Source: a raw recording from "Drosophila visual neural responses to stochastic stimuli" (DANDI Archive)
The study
The authors altered ion channel expression in single cell types of the fly motion-detection circuit to ask how the timing of excitatory and inhibitory inputs relates to the speed tuning of the direction-selective T4 and T5 cells. Mi1 is a medulla neuron that excites T4.

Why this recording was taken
It is one of many two-photon recordings of Mi1, from manipulated and control flies, collected to measure visual responses. This living female Drosophila overexpresses the potassium channel slowpoke in Mi1 (Mi1_GC6f_slo). The one grey panel shows GCaMP6f fluorescence in Mi1 in the optic lobe (brighter when calcium rises; 930 nm excitation). Visual stimuli were used in the session, but what was shown during this clip, and when, is not stored. The clip is an excerpt (raw frames 6637-7416 of 10105), 4 raw frames averaged per movie frame: 195 frames, about 0.31 s apart, 0-59.69 s, assuming 13 Hz (the series header says 3 Hz, taken as an error). Averaging hides faster changes. Frames appear already motion-corrected, so jumps or black margins may remain; bleaching is uncorrected. Horizontal stripes or uniform flicker are probably stray stimulus light. Contrast is fixed within this movie only; scale and orientation are unknown.

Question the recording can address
Does fluorescence in the labelled Mi1 processes change during the clip and, if so, where, when and how uniformly across the field? It was not chosen for an event and may be uneventful.

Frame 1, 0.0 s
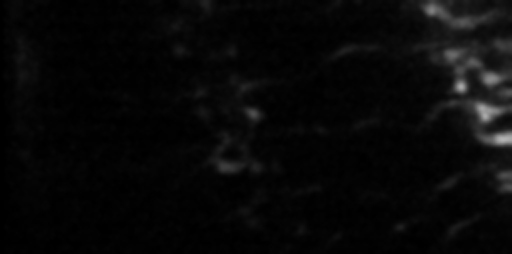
Mi1 is a columnar neuron of the fly's medulla, repeated across columns that each sample one point in visual space. From other work, its dendrites branch in M1 and M5 (PMC7655108) and it arborises again in M9–10 (PMC5435463). L1, which light hyperpolarises, inhibits Mi1 (PMC6079023) through glutamate, so brightening relieves that inhibition and Mi1 depolarises. Calcium then enters, and Mi1, which is cholinergic, excites T4 dendrites in M10 (PMC5435463). Here Mi1 also carries extra slowpoke, a potassium channel opened by calcium and depolarisation, which should hasten repolarisation and could shorten or shrink its signals. The recording can show where and when Mi1 calcium changes, but without a control or stimulus times it cannot isolate the channel's effect.

At this moment GCaMP6f is brightest in a dense group of swellings and thick branches at one side of the field, probably the arbors of several neighbouring Mi1 cells in one layer. Thin neurites lead away from it toward a second, dimmer group of varicosities, and a third, very faint band lies beyond that. Three tiers would suit Mi1's three arbor levels, but which layers these are cannot be told. The brightness differences may reflect resting calcium, indicator level, process thickness or focal depth, so one frame cannot say which branches are active. This is the baseline for later comparison.

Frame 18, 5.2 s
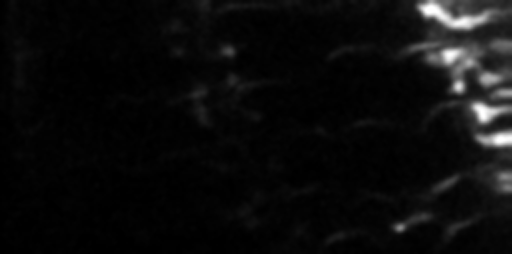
Mi1 calcium is rising and falling separately in different cells or branches, as expected if each column samples its own point in space. The first frame was not a true resting baseline: a ring of varicosities in the dimmer arbor layer was already elevated and had faded by 0.9 s, when much of the brighter layer also dimmed.

A pair of processes at the edge of the bright layer then flared at 2.5 s, lost about half its brightness by 3.4 s and flared again at 3.7-4.0 s. Two round swellings in the same layer rose sharply at 3.1 s and stayed high, and several varicosities in the dim layer brightened briefly at 3.4-3.7 s. By 5.2 s several thick branches of the bright layer are well above their starting level, while the nearby pair has settled to a modest one.

Local contrast changes, relieving L1 inhibition column by column, could produce this, but spontaneous activity could too. A slight focal shift, suggested by altered branch shape at 0.9 s, may add to the early dimming. Extra slowpoke evidently does not abolish Mi1 calcium signals, though its effect on their size or duration cannot be judged here.

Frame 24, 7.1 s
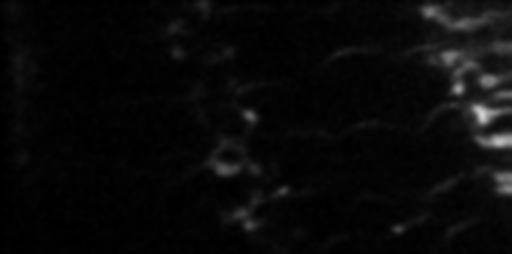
Mi1 calcium is now falling across the strongly labelled layer while rising in a subset of the dimmer layer's varicosities. The decline is staggered: one cluster of branches peaks near 5.5 s and has largely dimmed by 6.2 s, whereas neighbouring thick branches go on rising to about 5.8 s and drop mainly by 6.5-6.8 s. A swollen-tipped process at the layer's edge flares several-fold by 5.5-5.8 s and is almost gone by 7.1 s. A neurite segment nearer the dimmer layer flares with it, so the two may be parts of one axon.

In the dimmer layer, a ring of varicosities, probably the one elevated at the start, emerges at 6.2 s and keeps rising. An adjacent swelling follows at 6.5 s and another cluster by 7.1 s, while a varicosity that was bright at 5.2 s fades.

Columns leaving and entering a depolarised state at different times, as local contrast changes, would explain this. The rising varicosities probably belong to other Mi1 cells than the fading branches, though compartments of one cell could differ. Slight focal drift may contribute around 6.8 s, but the earlier staggered changes point to calcium. Repolarisation, perhaps aided by slowpoke, and calcium clearance would both dim GCaMP6f.

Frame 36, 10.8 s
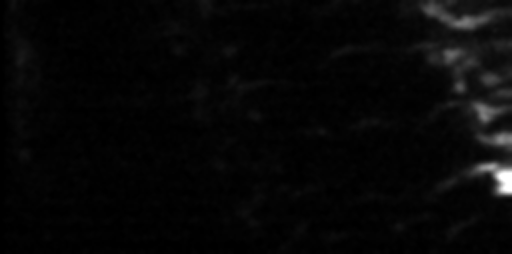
Mi1 calcium falls in both arbor layers, the strongly labelled one first, then rises again almost only in the strongly labelled one. The thick branches lose about half their signal between 7.1 and 8.0 s and lie near their floor from about 8.6 to 9.5 s. The ring and neighbouring varicosities in the dimmer layer hold until about 7.7 s, weaken by 8.3 s and have nearly vanished by 8.9 s.

Between 9.5 and 10.2 s several of the thick branches brighten together, and a pair of processes at the layer's edge, probably the pair that flared at 2.5 s, saturates the display by 9.8 s. Its attached neurite brightens near the arbor, so calcium is probably elevated there too. By 10.8 s the other branches have fallen back, but the pair remains saturated, so its true peak is hidden.

A shared input change, such as brightening over several columns, with one cell driven hardest, could explain this; spontaneous activity could too. Focal shift or stray light alone fits poorly, because the dimmer layer and background do not brighten. Even with extra slowpoke, then, one Mi1 arbor can sustain a large calcium signal for at least 1 s.

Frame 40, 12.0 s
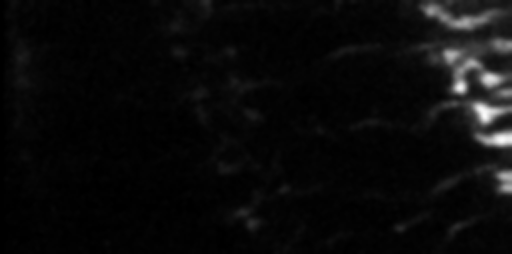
Mi1 activity shifts between cells: the strongly driven arbor recovers while many of its neighbours become active. The pair of processes at the layer's edge stays saturated to 11.1 s, then dims through 11.4-11.7 s until its two branches separate again. Its attached neurite fades sooner, perhaps because a thin process clears calcium faster, although saturation hides when the pair itself began to fall.

The other thick branches are lowest around 11.1-11.4 s, recover slightly at 11.7 s and brighten sharply together by 12.0 s, along with a neurite leaving them. Unlike the rise at 10.2 s, this one also reaches the dimmer layer, where two neighbouring varicosities appear and the ring returns faintly.

Near-synchronous recruitment suggests input shared by several columns, such as local brightening, though spontaneous activity remains possible. A general gain or light change fits poorly, because the pair does not rise again and the background stays dark. Whether slowpoke hastened the pair's recovery cannot be judged without controls.

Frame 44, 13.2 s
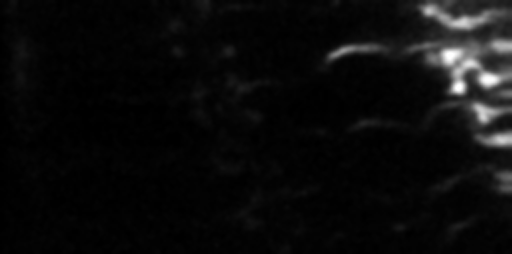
Mi1 activity is now shifting along the strongly labelled layer, with cells at one end losing calcium while those toward the other hold or gain it. The pair at the layer's edge continues to recover by 12.3 s. The thick branches next to it peak around then and sink through 13.2 s, whereas a swelling farther along brightens steadily throughout.

Near that swelling, a neurite running between the layers is faint until 12.3 s, then climbs to 13.2 s, probably as calcium rises along the axon of the same or a neighbouring cell. Drift into focus could exaggerate this, but nearby branches keep their shapes.

In the dimmer layer, the two varicosities recruited at 12.0 s and the ring fade by 13.2 s, and no varicosity clearly rises with the neurite, perhaps because its terminal lies outside the plane.

Local brightening passing across neighbouring columns would fit this order; independent or spontaneous changes remain possible.

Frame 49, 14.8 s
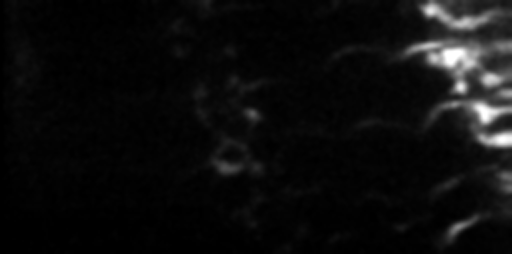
Mi1 cells repeat the sequence of shared decline and recruitment, but with a different set of branches taking part. Calcium sinks through most thick branches to a low near 14.2 s, then rises sharply by 14.5 s. By 14.8 s the largest swelling and two other branches are still high or rising, along with two neurites leaving the layer, whereas two rounder swellings are already fading. A process farther along the layer climbs more gradually, from about 13.8 s.

In the dimmer layer, the ring begins to return at 14.2 s, while the thick branches are still low, and is clear by 14.5 s beside two varicosities. Its lead suggests different columns are recruited at slightly different times, perhaps by passing brightening.

The neurite between the layers that peaked near 13.2 s keeps fading as the segment nearer the arbor brightens, so these probably belong to different cells. Focal drift could contribute, but the changes start at different times.

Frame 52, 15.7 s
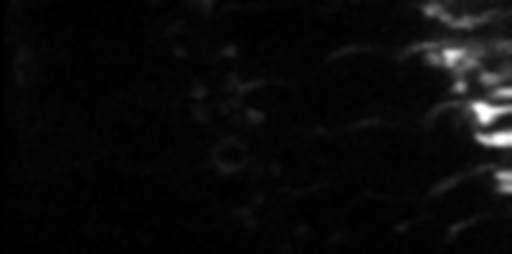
Mi1 calcium is now withdrawing from both ends of the strongly labelled layer while cells between them stay elevated or are newly recruited. A process at one end dims sharply by 15.1 s. The largest swelling, its rounder neighbours and the process at the other end decline more gradually through 15.7 s.

Between them, a forked branch and the thick branch beside it stay high with small dips and are driven into saturation by 15.7 s, so their peak is hidden. A short neighbouring process dips at 15.1 s and then climbs with them, and a pair of branches on their other side rises from 15.4 s together with the neurite segment next to it, probably part of the same cell.

The curved neurite meeting the forked branch fades even as that branch climbs. Faster calcium clearance in a thin process could contribute, but it would not by itself explain opposite trends; the neurite may belong to another cell. In the dimmer layer, the ring and the brightest varicosity fade.

Simultaneous rises and falls argue against a uniform gain or light change. Loss at both ends does not fit a single one-way sweep of brightening, but patchy input or spontaneous activity could explain it.

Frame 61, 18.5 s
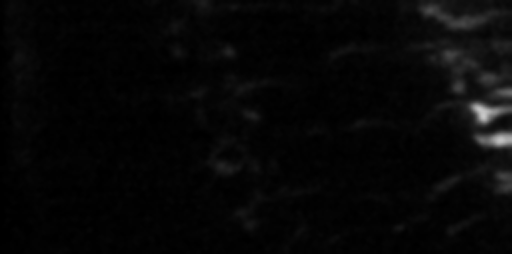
Mi1 cells in the strongly labelled layer are returning toward low calcium one after another, while a few varicosities in the dimmer layer begin to rise. The largest swelling loses most of its signal between 16.0 and 16.6 s. The edge pair fades by 17.2 s, but the forked branch and its thick neighbour are saturated to about 17 s, stay near that limit until about 17.8 s and are clearly dimmer by 18.5 s. Some arbors thus hold high calcium for at least 2 s despite extra slowpoke, probably through sustained or repeated input, with slow indicator decay prolonging the tail.

An outer neurite near the edge pair brightens to about 16.6 s as the pair dims, then fades. It barely changed when the pair saturated at 10.2 s, although the segment next to the pair lit up then, so this outer stretch probably belongs to a different cell running alongside; slight focal drift could contribute.

In the dimmer layer, the ring nearly disappears by 16.6 s and re-emerges from 17.8 s, along with a neighbouring varicosity. Its rise against the other layer's fall again suggests different columns with separately timed input, visual or spontaneous, rather than a global light change.

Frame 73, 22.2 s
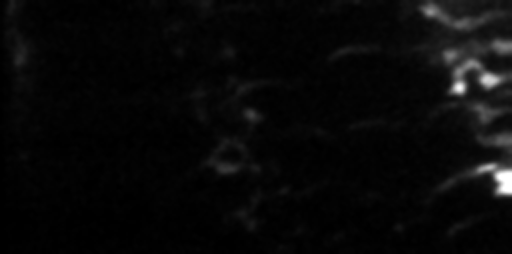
Mi1 calcium passes from one arbor to others: the forked branch and its thick neighbour complete a slow decline while two separate groups are recruited in turn. That decline, with a brief bump at 20.6 s, reaches its floor by 21.5 s, far slower than the new onsets, consistent with waning input plus slow calcium clearance and indicator decay.

The edge pair stays low through 20.9 s, then saturates by 21.5 s, and its attached neurite brightens near the arbor and stays bright, supporting their belonging to one cell. By 22.2 s two round swellings and the arch joining them flare together, probably as branches of another Mi1 cell.

In the dimmer layer, the ring's return at 18.5 s proves brief; it is almost gone by 19.1 s, returns faintly at 20.9 s and is clear by 21.5 s with a neighbouring varicosity. A branched cluster of varicosities flares alone at 19.4 s. The edge pair flared without the ring at 10.2 s, so they probably belong to different cells that share input here. In the faint third band, a compact spot climbs from about 19.4 s, peaks at 21.5 s and falls by 22.5 s, probably calcium in an arbor of another layer.

Focal drift may contribute to the general dimming at 20.3 s, but not to such selective recruitment. Visual or spontaneous input remains possible.

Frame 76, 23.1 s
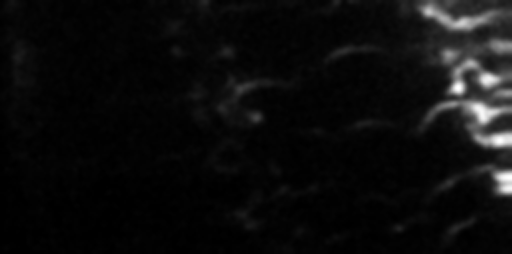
Mi1 activity returns to the forked branch and its thick neighbour, so their long decline has ended in a new calcium rise. Both are still low at 22.5 s, begin to brighten at 22.8 s and are strongly elevated by 23.1 s, a much faster rise than the preceding decay. The curved neurite meeting the forked branch brightens with them, making it more likely that they belong to one cell, which I left open at 15.7 s.

The edge pair is meanwhile recovering: its two branches separate again by 23.1 s and its neurite fades from 22.5 s. The round swellings and arch stay high, while the long process at the far end of the layer brightens by 23.1 s.

In the dimmer layer, the ring fades from 22.5 s and is almost gone by 23.1 s, as a neighbouring hooked neurite brightens. A slight focal shift could contribute there, but recruitment of another column, by visual or spontaneous input, is also plausible.

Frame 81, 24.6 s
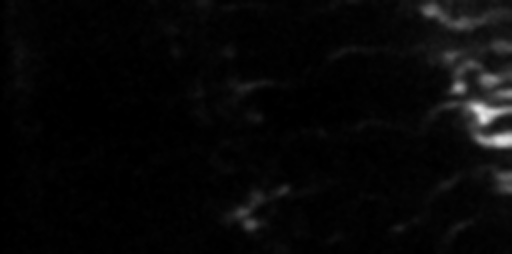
Mi1 calcium is falling through most of the strongly labelled layer while a separate arbor in the dimmer layer switches on. The forked branch and its thick neighbour stay saturated to about 24.0-24.3 s and only begin to emerge from saturation by 24.6 s. Their curved neurite is bright until 24.0 s and nearly gone by 24.6 s. If it belongs to the same cell, this again fits faster calcium clearance in a thin process, although saturation hides when the thick branches began to decline.

The long process at the layer's far end peaks near 23.4 s and then fades, as do the round swellings and arch, and the edge pair keeps recovering.

In the dimmer layer, a branched cluster of varicosities beyond the ring is faint at 23.7 s, clear by 24.0 s and brightest around 24.3 s. No process in the other layer clearly rises with it, so its cell's arbor there may lie out of plane. Focal drift could add to the widespread dimming at 24.6 s, but the cluster's rise against its neighbours' fall suggests separately timed column input, visual or spontaneous.

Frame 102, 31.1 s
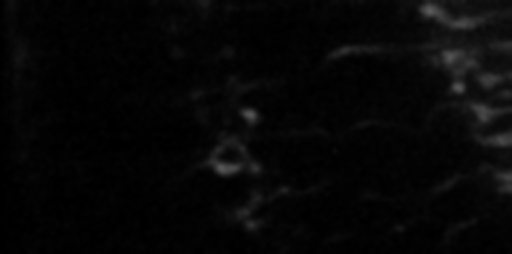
Mi1 activity moves from the strongly labelled layer to the dimmer one: a shared calcium rise dies away, then separate varicosities switch on. The forked branch and its thick neighbour are saturated again at 25.8 s, joined by the long process at the layer's far end. That process has mostly faded by 26.2 s, whereas the forked branch and its neighbour rise again at 26.8 s, fall mainly by 27.7 s and then sink unevenly to 31.1 s, as expected when input wanes and calcium clears. Their curved neurite hardly responds at 25.8 s, so it does not simply follow these branches.

The whole layer is lowest near 30 s, as it was near 9 and 20 s. Lows about 10 s apart suggest a slow drive shared by many columns, such as a repeating stimulus, beneath the separate flares.

In the dimmer layer, the branched cluster of varicosities reappears at 30.2 s and peaks at 30.5 s, as the ring and a neighbouring varicosity begin to rise. By 31.1 s the cluster is fading while the ring is bright, along with a neurite between the layers. The ring faded before the cluster rose around 24 s, so there is no fixed spread from one cell to the next. The edge pair flares modestly at 29.5 s and is low again when the ring brightens, again suggesting different cells. A slight focal shift could exaggerate the ring's appearance at 31.1 s.

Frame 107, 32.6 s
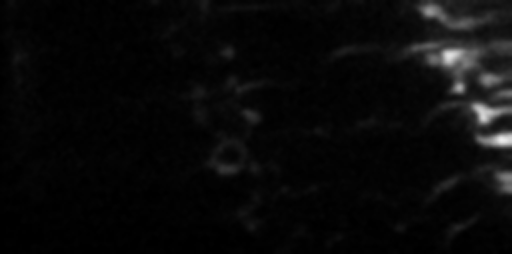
Mi1 cells in the strongly labelled layer regain high calcium together as the shared low near 30 s ends. These branches stay low until 31.7 s. The forked branch and its thick neighbour then rise abruptly by 32.0 s and stay high, while the long process at the layer's far end brightens with them but fades by 32.6 s. The largest swelling climbs more slowly and is brightest at 32.6 s, when a neurite beside it also brightens, suggesting a later or more prolonged input to another cell. The edge pair rises only modestly, peaking near 32.3 s.

The curved neurite meeting the forked branch brightens only slightly over these frames. As at 25.8 s, the branch is driven strongly without it, so either this thin process is recruited only by stronger input or it belongs to a different cell that shares some of that input.

In the dimmer layer, the ring and its neighbouring varicosity fade overall. Shared but unequal column input fits, whether visual or spontaneous; a uniform light change does not.

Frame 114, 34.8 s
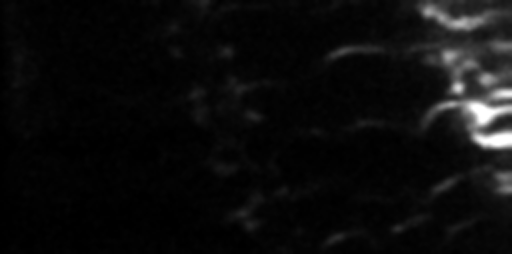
Mi1 activity moves along the strongly labelled layer, as one cell loses calcium and the forked-branch cell is driven again. The largest swelling and the neurite beside it peak together at 32.9 s, then decline through 34.8 s, probably in one cell whose input is waning. The forked branch and its thick neighbour dip at 33.2-33.5 s, rise strongly by 33.8 s and stay largely saturated. Their curved neurite, nearly flat until 33.5 s, now rises steeply over the same interval and remains bright. It thus joins this stronger bout after missing the weaker one, as a process needing stronger drive would, though a second cell sharing the input is also possible. Renewed depolarisation on top of incompletely cleared calcium would explain the branches' rise, whether visual or spontaneous. The round swellings and arch join by 34.8 s.

The neurite between the layers brightens from 33.8 s as the segment beside the swelling fades. They probably belong to different cells, though a slight focal shift could swap which segment is in plane.

In the dimmer layer, the ring nearly disappears by 34.2 s and is only faintly visible at 34.8 s, so its cell does not share this second rise.

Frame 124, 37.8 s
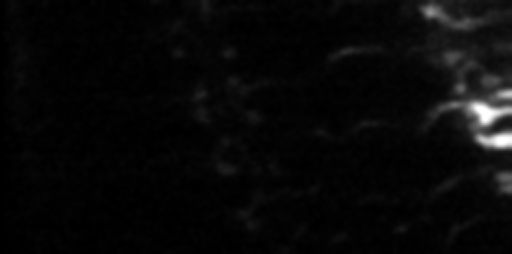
Mi1 cells are being driven for very different durations: brief signals pass through several cells while the forked-branch cell stays at high calcium. The short neurite with a swollen tip near the edge pair's arbor flares from 35.1 s, peaks at 35.4-35.7 s and is nearly gone by 36.9 s. A segment nearer the dimmer layer brightens with it, slightly earlier, as at 5.5 s, so both are probably one axon whose arbor lies out of plane. The round swellings and arch, and the neurite between the layers, also brighten by 35.4 s and then decline, while the edge pair peaks slightly later, around 36.0 s.

The forked branch and its thick neighbour remain largely saturated, now for about 4 s. Their curved neurite fades to 36.9 s and returns briefly at 37.5 s, when the branches also strengthen slightly, so a dip and renewed drive, largely hidden by saturation in the branches, is likely. Because all these cells carry extra slowpoke, differing input probably contributes to their durations, though expression may vary.

In the dimmer layer, the ring re-emerges by 37.8 s with a few varicosities, although a focal shift could add to this.

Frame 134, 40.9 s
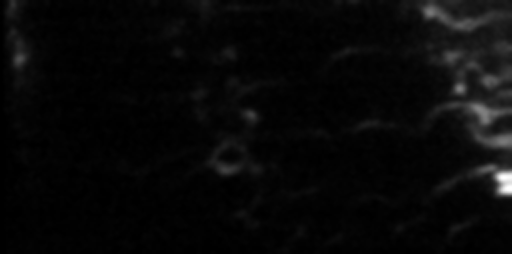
Mi1 calcium hands over from the forked-branch cell to the edge-pair cell. The forked branch and its thick neighbour emerge from saturation by about 38.2 s, decline unevenly with a brief recovery at 40.0 s and are far dimmer by 40.9 s, ending about 4 s of near-continuous saturation within a longer period of high signal, as waning input and calcium clearance would produce. The edge pair stays low through 40.6 s, then nearly saturates by 40.9 s as its neurite brightens near the arbor, again supporting one cell with a rapid onset.

In the dimmer layer, the branched cluster and its neurite flare at 38.8-39.4 s and fade by 40.3 s. The ring, nearly gone in between, returns at 40.0 s, before the edge pair, further evidence for separate cells. The curved neurite peaks at 40.0 s with the forked branch and is already fading when the ring peaks at 40.6 s, so renewed drive explains its return better than a focal shift.

In the third band, beyond the dimmer layer, the spot that brightened at 21.5 s climbs again from about 39.7 s, ahead of the edge pair as before. It is probably another arbor recruited by partly shared input, though movement into plane is possible. The selective flares fit separate column inputs, visual or spontaneous.

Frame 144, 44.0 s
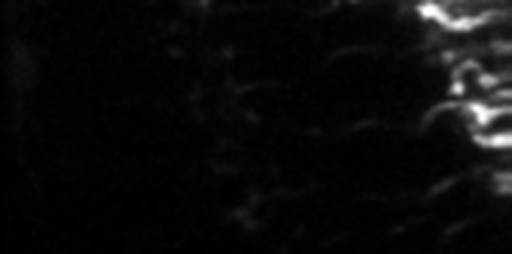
Mi1 calcium passes from the edge-pair cell to the round swellings and then back to the forked-branch cell. The edge pair stays saturated through 41.8 s, while the forked branch and the long far-end process share a smaller, brief rise at 41.5 s. By 42.5 s the pair's branches separate and its neurite dims near the arbor, just as the round swellings and arch flare, then stay elevated. The forked branch, its thick neighbour and curved neurite climb from 43.1 s and are highest at 44.0 s, here behaving as one cell, as the far-end process also climbs.

The swellings lie beyond the forked branch from the edge pair, so this order skips a cell and does not fit a simple one-way sweep. Partly shared, separately timed inputs fit better, visual or spontaneous.

In the dimmer layer, the ring is almost gone by 41.5 s while the edge pair stays high, further separating them. The branched cluster and its neurite brighten at 43.1-43.4 s, then fade. The spot in the third band peaks near 41.2 s and fades in place by 44.0 s, leaving the faint band around it. Structures in the dimmer layer keep their shapes meanwhile, so falling calcium in an arbor explains this better than loss of focus.

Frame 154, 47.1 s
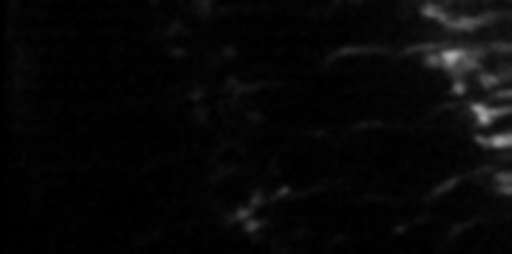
Mi1 calcium leaves the cells driven together at 44.0 s and rises in the largest swelling's cell. The far-end process stays bright to 44.9 s, then sinks steadily. The forked branch and its thick neighbour stay high, touching saturation only around 44.0 and 44.9-45.2 s, until about 46.8 s and are clearly dimmer by 47.1 s. Their curved neurite has mostly faded by 44.9 s while they remain high and mostly unsaturated. Faster clearance in a thin process may contribute, but the branches were also strongly driven without this neurite at 16.0 and 25.8 s, so weaker or separate recruitment is at least as likely.

By 47.1 s the largest swelling brightens with the neurite beside it, and the neurite between the layers rises modestly too. These segments now line up as one nearly continuous process. They peaked at different times at 14.8, 32.9 and 35.4 s, however, so two cells overlapping along one path remain more likely than a single axon.

In the dimmer layer, the ring peaks near 45.5 s and fades, then the branched cluster and its neurite brighten by 47.1 s. The edge pair stays low throughout. Separately timed column inputs, visual or spontaneous, still fit best.

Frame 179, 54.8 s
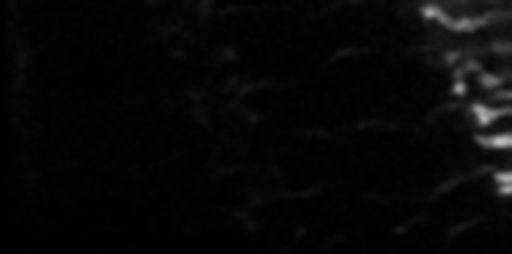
Mi1 activity moves through a chain of separate recruitments, then several cells of the strongly labelled layer rise. The largest swelling's cell loses most of its signal by 48.3 s, as the branched cluster fades and the ring and a neighbouring varicosity appear in the dimmer layer. A neurite near the cluster and a swollen process flare together at 49.5-49.8 s and are dim by 51.1 s, probably as parts of one cell.

The neurite between the layers rises from 49.8 s, stays bright for about 2 s to 51.7 s and is nearly dark by 52.3 s, while the segment beside the largest swelling stays faint, again suggesting different cells. It appears to continue into the hooked neurite, which brightens at 51.4-52.0 s. They flared separately around 13, 24 and 35 s, however, so one axon is uncertain. The cluster flares again at 51.7 s. The outer neurite near the edge pair has its strongest flare so far at 52.0 s while the pair itself stays low, confirming that it follows another cell.

The far-end process peaks at 51.4 and 52.6 s, and the round swellings at 52.6 s. The edge pair brightens modestly, peaking at 54.5 s, and by 54.8 s the forked branch and its thick neighbour are rising too, probably through partly shared input, visual or spontaneous, while the dimmer layer stays quiet.

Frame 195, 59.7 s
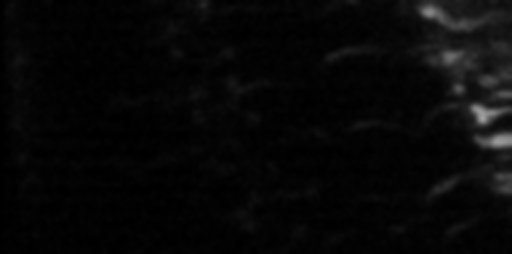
Mi1's forked-branch cell takes another strong input, the strongly labelled layer sinks to a shared low, and it begins to rise again as the clip ends. The forked branch, its thick neighbour and the curved neurite all peak around 55.7 s, while the edge pair is already low. By 57.2 s the neurite has lost most of its signal and the branches are much dimmer; after a small bump at 57.8 s they recover clearly at 59.1-59.4 s and slip by 59.7 s.

The layer's lows near 48.6 and 57.5 s continue those near 9, 20, 30 and 39 s. This rhythm of about 10 s, absent from the ring, points to slow input shared by many columns, most simply a repeating stimulus.

In the dimmer layer, the ring and a neighbouring varicosity flare with the 55.7 s peak and nearly vanish by 57.2 s. They could belong to the same cell, but the ring faded during this cell's rises at 23.1 and 33.8 s, so partly shared input fits better.

The largest swelling, the segment beside it and the neurite between the layers strengthen together at 58.8-59.4 s, another shared bout rather than proof of one cell. The outer neurite near the edge pair brightens while the pair stays low, as at 16.6 and 52.0 s. Individual Mi1 signals remain patchy and separately timed to the end; what slowpoke contributes stays unresolved.

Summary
Mi1 cells each serve one column of the medulla. From other work, light relieves L1's inhibition of Mi1 (PMC6079023), calcium enters and Mi1 excites T4. Here GCaMP6f shows Mi1 cells or branches gaining and losing calcium separately, on top of a slow rhythm shared by the strongly labelled arbor layer, which sank to lows near 9, 20, 30, 39, 49 and 57.5 s. In that layer, the edge pair flared nearly alone at 2.5 s, most strongly amid a smaller shared rise at 10.2 s, and again at 21.5 and 40.9 s. Many thick branches rose together near 12.0 and 14.5 s. The forked branch and its thick neighbour rose repeatedly, including at 23.1, 32.0 and 44.0 s, and stayed largely saturated from about 33.8 to 37.8 s. In the dimmer layer, the ring and branched cluster switched on briefly, without the shared rhythm, and a spot in a third, fainter band rose at 21.5 and 41.2 s. After a strong rise near 55.7 s the bright layer sank to a low and was recovering as the clip ended. Extra slowpoke does not abolish Mi1 signals, but its effect cannot be isolated here.

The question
Fluorescence changes repeatedly and unevenly, so the movie answers this clearly for the larger changes and partly for the fainter ones. A period of about 10 s carries roughly half the variation of the bright layer's average. The same period appears in five other recordings of the study, including two unmanipulated flies (weakest in one of these). A repeating visual stimulus is the simplest cause, though none is stored. The individual flares within each cycle differ between cells: at 13.2 s several arbors and the neurite between the layers are bright; at 23.1 s the edge pair, forked branch and curved neurite are; at 37.8 s the forked-branch group dominates. Resting levels barely fall, so bleaching is slight. Saturation hides peaks, and 0.31 s averaging hides fast events. Cell identity and layer remain unresolved.

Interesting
First, how long calcium stayed high differed widely: up to about 8 s above half-range in the forked-branch group, 4 s in the largest swelling, under 2 s in the edge pair and 1 s or less in the cluster. The forked-branch group also gave short bouts, so input probably matters more than a fixed property of the cell, but slowpoke level or calcium handling may differ. Identical local flashes, unsaturated imaging, slowpoke quantification and matched controls would test it.

Second, neurites did not simply follow the arbor they touch. The curved neurite often dimmed before its thick branches and hardly rose with them at 16.0 and 25.8 s, so faster clearance in thin processes is not enough; it may need stronger drive or belong to another cell. The segment next to the edge pair followed the pair closely, whereas the outer stretch flared without it at 16.6 and 52.0 s and is probably another cell. Volumetric imaging of single labelled cells with a calcium-insensitive reference would settle this.

Third, the ring and branched cluster sometimes followed one another (23–24, 30–31, 45–48 s), but they also rose together near 7.4 s, and over the whole clip their timing was no more linked than chance. Independent inputs to neighbouring columns are enough to explain them; mapping receptive fields and recording in darkness would test that.

